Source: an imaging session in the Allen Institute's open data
# After a brief interruption, the visual cortex of a resting mouse goes quiet and beats

This mouse was meant to run. Its wheel was linked to a striped pattern on a screen, so that the link could be broken now and then to see how visual cortex treats a failed prediction. Instead the mouse sat still, and for 26 minutes it faced stripes that hardly moved.

That stillness uncovered something else. When the stripes were replaced for a third of a second, neurons in two visual areas answered briskly, and then their firing fell to about half its usual level for almost two seconds. Within this lull the cells often rose and fell together three to five times a second. The same rhythm came and went all session. It took firing away from deep neurons and spared those nearest the surface, while during small body movements the deep neurons were excited and the rhythm stopped. In this animal, much of what a neuron did depended on its depth and on which of these states the circuit was in.

## The circuit and the experiment

Primary visual cortex (V1) receives the eye's signals through the thalamus, chiefly in layer 4. Layers 2 and 3 above it pass signals to other cortical areas, including the neighbouring lateromedial area (LM). Layer 5 below also sends output beyond the cortex. One influential theory holds that upper-layer neurons compare what the eye reports with what the animal's own movement predicts.

The mouse, a 16-week-old male, carried the calcium indicator jGCaMP8s in the cell bodies of excitatory and inhibitory neurons alike. A two-photon microscope followed 1,064 neurons in V1 and 942 in LM for 72 minutes, about 9.5 times a second. Four planes in each area ran from about 65 µm deep, at the top of layer 2, to 390 µm, probably upper layer 5. Activity is given either as fluorescence above a cell's resting level or as firing estimated from that fluorescence.

The standing stripes, or grating, were interrupted by three kinds of event, each lasting 0.35 s. A halt froze the grating. A blank replaced it with grey. A turn replaced it with a drifting grating rotated by 45° or 90°. There were 35 halts, 35 blanks and 70 turns. Before and after this block came a series of gratings flashed on grey every 0.7 s, drifting in random directions. Then followed a rapid series without gaps, one grating repeated at irregular intervals, a drifting grating with the same three interruptions, a movie and small patches. The wheel moved for 3% of the session, in 37 fidgets that typically lasted under four seconds.

The neurons saw well. Grating direction affected 81% of them, and 49% responded according to where a patch appeared. Turns excited 26% (45°) and 39% (90°). These responses partly followed each cell's ordinary preferences, but the same gratings excited only 13% and 11% in the flash series. Halts excited none. Freezing a grating that is already still changes nothing on the screen, so the halts are a clean control and say nothing about motor prediction.

## A brief event leaves a long lull

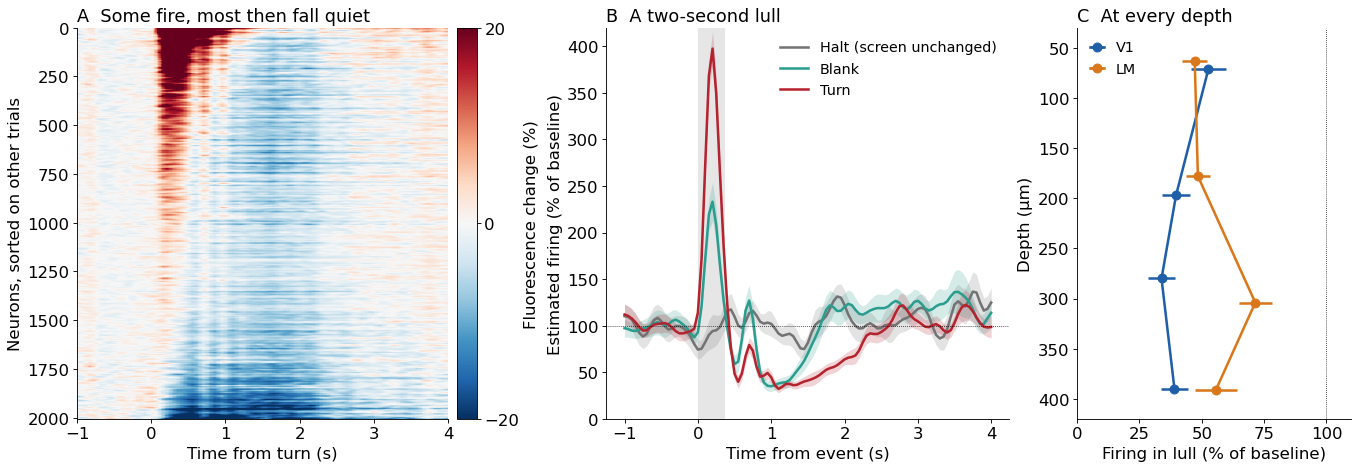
*Responses to interruptions of the standing grating. Grey bars mark the event; bands and error bars are standard errors.*

During a turn, firing across the population briefly rose about fourfold. It then dropped below baseline half a second after the turn began, reached a low of 35% near 1.2 s, and regained 90% only at 2.4 s. Between 1.2 and 2 s it averaged 48% of baseline, across 38 turns that were free of movement and of other events. In that window 60% of neurons reliably dimmed, about 30% showed a reliable fall in estimated firing, and fewer than 2% were still excited. Every plane took part. In V1 at 280 µm, probably layer 4, 81% of cells dimmed and firing fell to 34%. Blanks left an equally deep but shorter lull, over by about 1.7 s. After halts, firing stayed at 101%.

The cells were not simply tired. Those that had not answered the turn fell as far as those that had. Spontaneous population bursts of the same size were followed by only a slight dip. The mouse did not blink, and the lull was as deep with a large pupil as with a small one. Swelling blood vessels can dim an image on this time scale and may contribute. But within each plane the busiest cells lost 6.3% of their raw brightness and the quietest 2.5%, which points to lost firing.

Other stimuli had a weaker effect. The same turns interrupting a drifting grating lowered firing only to 79%, though these 16 events came later in the session and started from a lower baseline. A grating flashed repeatedly on grey left a dip to about 60% that was over by 1.2 s. The likeliest explanation is that a large, abrupt change in a settled scene makes the whole circuit lose its background drive. Cells would then fall quiet regardless of their own part in the response.

## The lull contains a rhythm

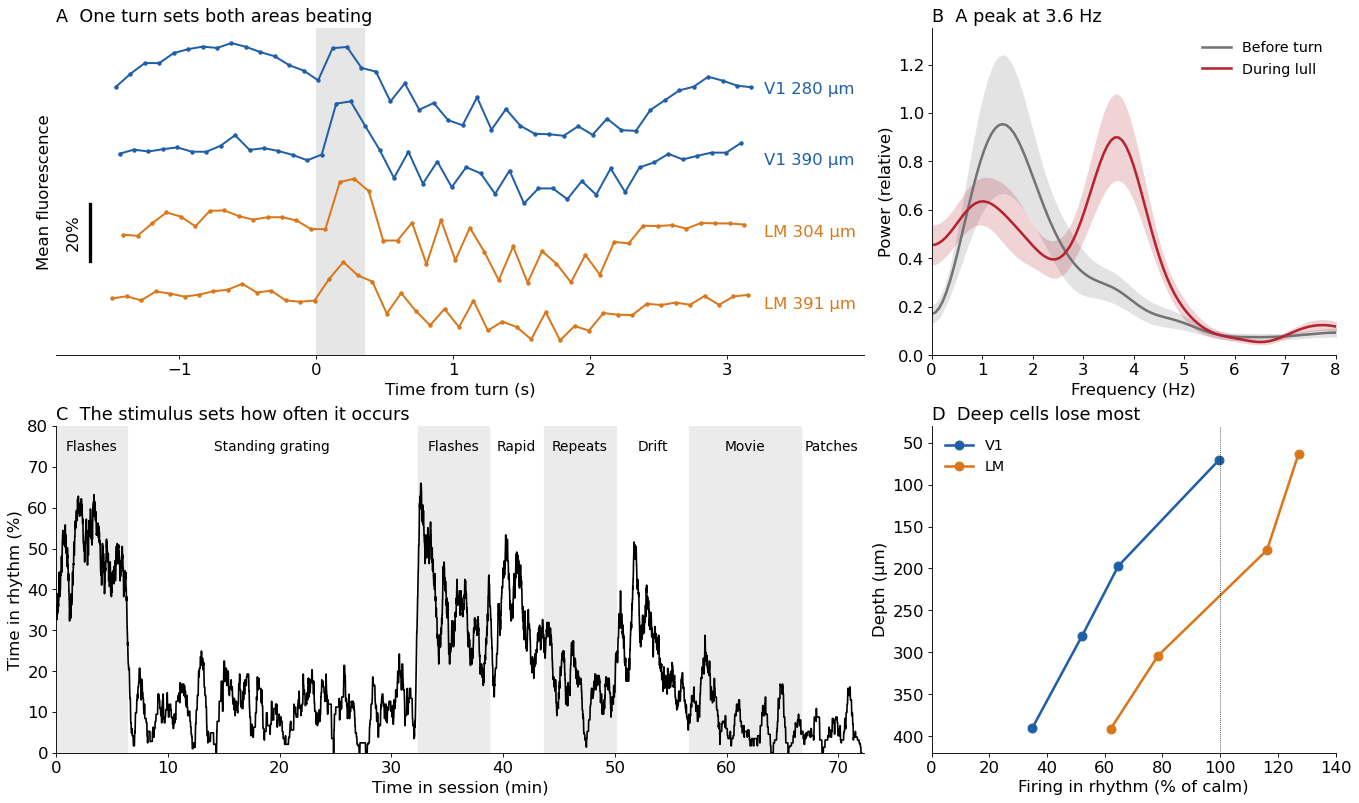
*A shows one clear example. In C, the average response to each flash is excluded. D shows spontaneous bouts, with the rhythm judged from the other area.*

The quiet period was not flat. Activity in V1 and LM rose and fell together, with a spectral peak at 3.6 Hz, and about two thirds of turns were followed by a strong bout. Fluctuations in this band nearly doubled in amplitude after a turn, and they did not grow after halts. Turns followed by a stronger rhythm had a deeper lull, with firing at 34% of baseline against 61% for the rest. Nearly every neuron fluctuated in the same direction as the population. Shaking of the brain would be expected to brighten some cells and dim others.

What was on the screen set how often the rhythm appeared. Strong bouts filled 49% and 36% of the two flash series, 7% of the time between events in front of the standing grating, and under 10% of the movie. When the flashes first gave way to the standing grating, the share fell from 45% to 12% from one minute to the next, with no change in pupil size. It jumped from 11% to 58% when they returned. Flashes probably help to pace the rhythm, but it has a tempo of its own: during the rapid series, gratings changed 3.75 times a second while the cortex beat close to 5 Hz.

It all but vanished during movement. Bouts occupied 1% of fidgeting time and 20% of still time. One to two seconds after a fidget ended, they occupied 36%, although the pupil was then half again its usual width. The rhythm is therefore not just a sign of drowsiness.

Electrical recordings in other mice have found a 3–5 Hz oscillation that visual stimuli can trigger and that makes V1 neurons less responsive (Einstein and colleagues, 2017). It has been tied to the loop between thalamus and cortex (Nestvogel and McCormick, 2022), although its origin is disputed, and a similar oscillation grows as a stimulus becomes familiar (Gao, Lim and Chubykin, 2021). The rhythm here is probably the same phenomenon. A reasonable guess is that the thalamus switches from steady firing to bursts separated by silence, leaving the cortex with pulses of input. The thalamus was not recorded, and one session cannot show whether familiarity mattered.

## Deep cells lose firing and part of the picture

During spontaneous bouts, V1 neurons fired at 99%, 65%, 52% and 35% of their calm rate, going from the top plane to the deepest. LM showed the same slope from a higher start: 127%, 116%, 78% and 62%. The topmost neurons thus kept or gained activity in a state that took one to two thirds of it from the deepest. This also shows that the lull after a turn is more than an ordinary bout, because that lull halved firing in the top planes too.

Visual signals weakened but survived. In the rapid series, well-driven cells gave 27% smaller responses to their preferred grating when the rhythm was strong than when it was weak. The loss reached 44% in deep V1. The whole population still identified which of 14 directions was on the screen on 94% of trials, against 97% in calm periods, but two thousand cells leave much to spare. Random sets of 200 fell from 83% to 69%, and the two deeper planes of each area lost most. The strength of the rhythm just before a grating did not predict the overall response. The cost is therefore brief, and some of the link may run the other way, with strong responses breaking the rhythm.

A plausible mechanism is that deep neurons live on continuous input and lose much of it in the gaps between beats. Superficial neurons, which fire sparsely, may be driven just as well by synchronous volleys.

## A pause and a rebound follow the end of a flash

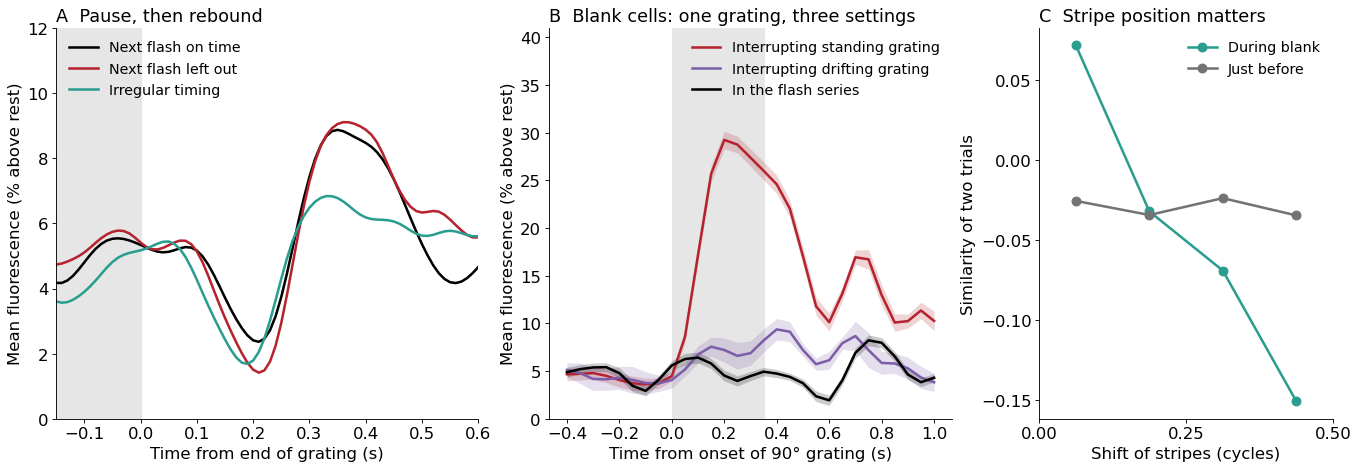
*A follows all neurons after a grating ends. B and C follow the 312 neurons excited by blanks. Similarity in C is the correlation between two trials' departures from the average pattern.*

When a flashed grating ended, mean fluorescence fell from 5.4% to 2.4% above rest within 0.21 s, then rebounded to 8.9% at 0.35 s. The swing was reliable in 74% of neurons. At depths near 190 µm in both areas, the average neuron was more active in the rebound than it had been during the grating. In the deepest planes the two were about equal. Gratings excited a minority of cells without raising the average: in the irregular series, the population reached about 10% after more than a second of plain grey, twice its level during the grating.

The rebound could easily be mistaken for prediction. In the flash series the next grating was due 0.33 s after the last one ended, so activity climbed just ahead of it. When that grating was left out, activity peaked on schedule and at full size, 9.1%.

But the timing belonged to the preceding stimulus. The pause came at 0.18–0.22 s and the peak at 0.32–0.36 s in six settings. These included irregular repeats, gaps in the rapid series, and the ends of turns and blanks, when nothing further was due. The rebound was smaller with irregular repeats, peaking at 6.8%, so expectation could still affect its size. The start of a flash also brought a dip after about 0.2 s, so the pause is not special to endings. The fixed delay suggests that an abrupt change sets off a wave of inhibition followed by release, perhaps the first cycle of the rhythm itself.

## Blank cells carry a trace of the vanished stripes

Replacing the standing grating with grey excited 312 neurons: 20% of those in LM and 11% in V1. They look at first like general detectors of surprise. Of these blank cells, 79% also answered a turn, compared with 41% of other cells.

Their response depended sharply on the setting. A 90° grating took them to 25% above rest when it interrupted the standing grating. The same grating in the flash series left them at 4%, about their idle level. When it interrupted a drifting grating, where events were about as rare, they reached only 8%, and blanks there took them to 13%. With only eight events of each kind, this suggests that rarity alone was not enough and that a still preceding image mattered.

The fidgets supplied a natural test of why. Each one nudged the wheel and parked the stripes in a new position. Every blank was the same grey screen and evoked a broadly similar pattern of activity, yet the departures from that pattern depended on where the stripes had been. After similar positions the departures were alike, with a correlation of +0.07. After positions with light and dark exchanged they tended to be opposite, at −0.15. The effect was modest but graded, appeared in both areas, and was not explained by elapsed time or gaze. About one in a hundred shuffles of the ten parked positions matched it. Just before the blank, the same cells showed no trace of stripe position.

The probable cause resembles an afterimage. On this account the visual pathway adapts to fixed light and dark bars until the cortex hardly registers them, and removing them then acts as a new stimulus. This could begin as early as the retina. One result resists the simplest version: a cell's response to the blank was unrelated to its response to those stripes flashed on grey. Part of the signal may be a less specific response to change. Other work has likewise found that sensory properties can account for apparent mismatch signals (Muzzu and Saleem, 2021), although that interpretation is disputed.

## Orientation-tuned cells tire only a little

Neurons tuned to the standing grating's orientation came through the 26 minutes with no lasting loss. In 57 such cells, the response to a drifting version was 45% above rest in the flash series before, and 45% in the series after. There was a hint of a brief after-effect: over a dozen trials in the first minute, responses to that orientation were 10–25% low while other orientations were unaffected.

One flash weakened the next only modestly. Once leftover calcium was allowed for, responses to a preferred grating were between 0 and 9% smaller after a similar grating than after a perpendicular one, depending on the measure. In the irregular series, fluorescence reached the same level after a 0.33 s gap as after gaps longer than 1.4 s, but estimated firing was about a quarter lower. Prolonged repetition also went with a decline, from 44% over the first ten of 322 repeats to 32% over the last fifty, and a slow change of state could have contributed to that.

The small cost of the long wait is compatible with the afterimage account. If adaptation to still stripes occurs early in the pathway and is tied to their position, cortical cells would be little driven during the wait and would remain largely ready for moving stripes.

## Depth divides the circuit across both areas

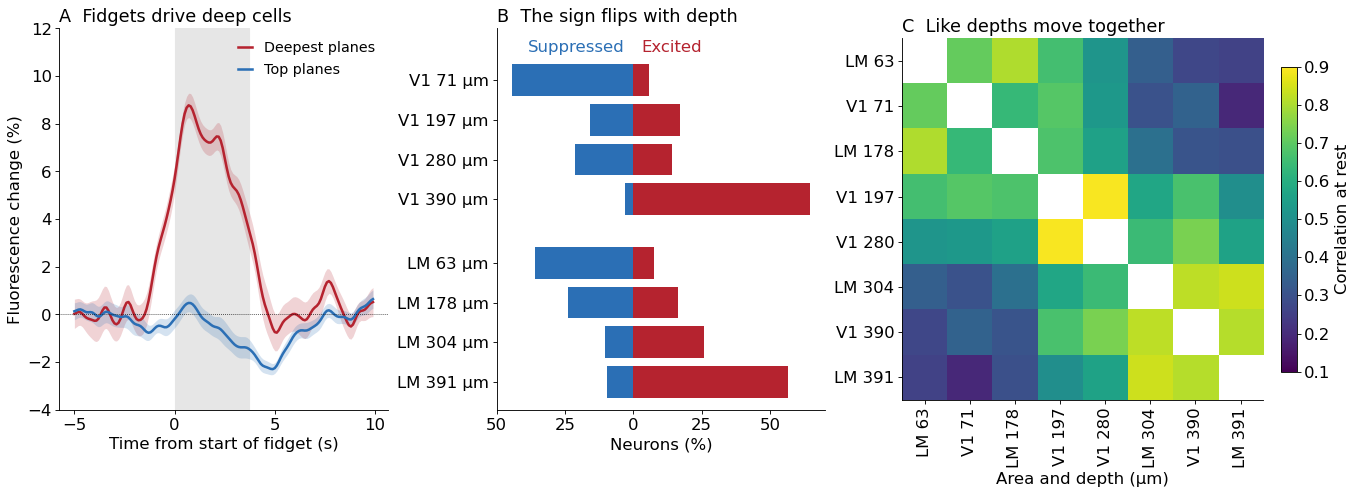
*A and B show fluorescence changes in 33 well-separated fidgets; the grey bar is a typical fidget's length. C compares the average activity of each plane during undisturbed rest.*

Fidgets widened the pupil by about half, shifted the eyes and split the neurons by depth. At 390 µm they excited 65% of V1 cells and 56% of LM cells, and dimmed only 3% and 9%. In the top planes they excited only 6% and 7%, and dimmed 44% and 36%. The superficial decreases were small. Only about one cell in ten showed a reliable fall in estimated firing, and the plane's average did not drop at first. Deep activity began rising roughly a second before the wheel or the eyes moved.

That head start argues against brain motion or a shifting image as the cause. So does the behaviour of the same cells when the wheel was still. Superficial cells tended to be less active as the pupil widened and deep cells more, and a cell's relation to the pupil predicted its response to fidgets, with a correlation of 0.4–0.5.

The division persisted at rest. Deep V1 tracked deep LM with a correlation of 0.81, and the two top planes tracked each other at 0.71. The top and bottom of V1, only about 320 µm apart, correlated at just 0.35, and those of LM at 0.27. This ordering held in all ten stretches of rest examined. It is a contrast between extremes, since neighbouring planes within an area reached 0.89. Light leaking between planes would have favoured the opposite result, and almost no cell appeared in two planes. Accounting for pupil size and the rhythm narrowed the gap, to about 0.69 between areas against 0.44–0.54 from top to bottom. Shared state therefore explains much of the division, though not all. These figures describe populations: individual pairs of neurons averaged only 0.02–0.12.

In other mice, acetylcholine-releasing axons in visual cortex signal movement, and stimulating them enhances responses in layer 5 while leaving layers 2 and 3 unchanged (Yogesh and Keller, 2024). Such a signal, together with steadier thalamic input, could lift the deep cells in both areas at once. Why the superficial cells dim is less clear. They were dimmest just after a fidget, as the rhythm returned, and either local inhibition or swelling blood vessels could be responsible.

## What this session adds

In one resting mouse, an interruption of a still scene produced a chain of events: a response that retained something of the old image, a pause, a rebound, and a lull, often rhythmic, lasting about five times as long as the interruption. Several links in that chain resemble anticipation or surprise, yet they arose with no running from which to predict the scene. The measurements establish their size, timing and depth profile in this animal. The roles of the thalamus, early adaptation and acetylcholine remain proposals, and excitatory and inhibitory neurons could not be told apart.

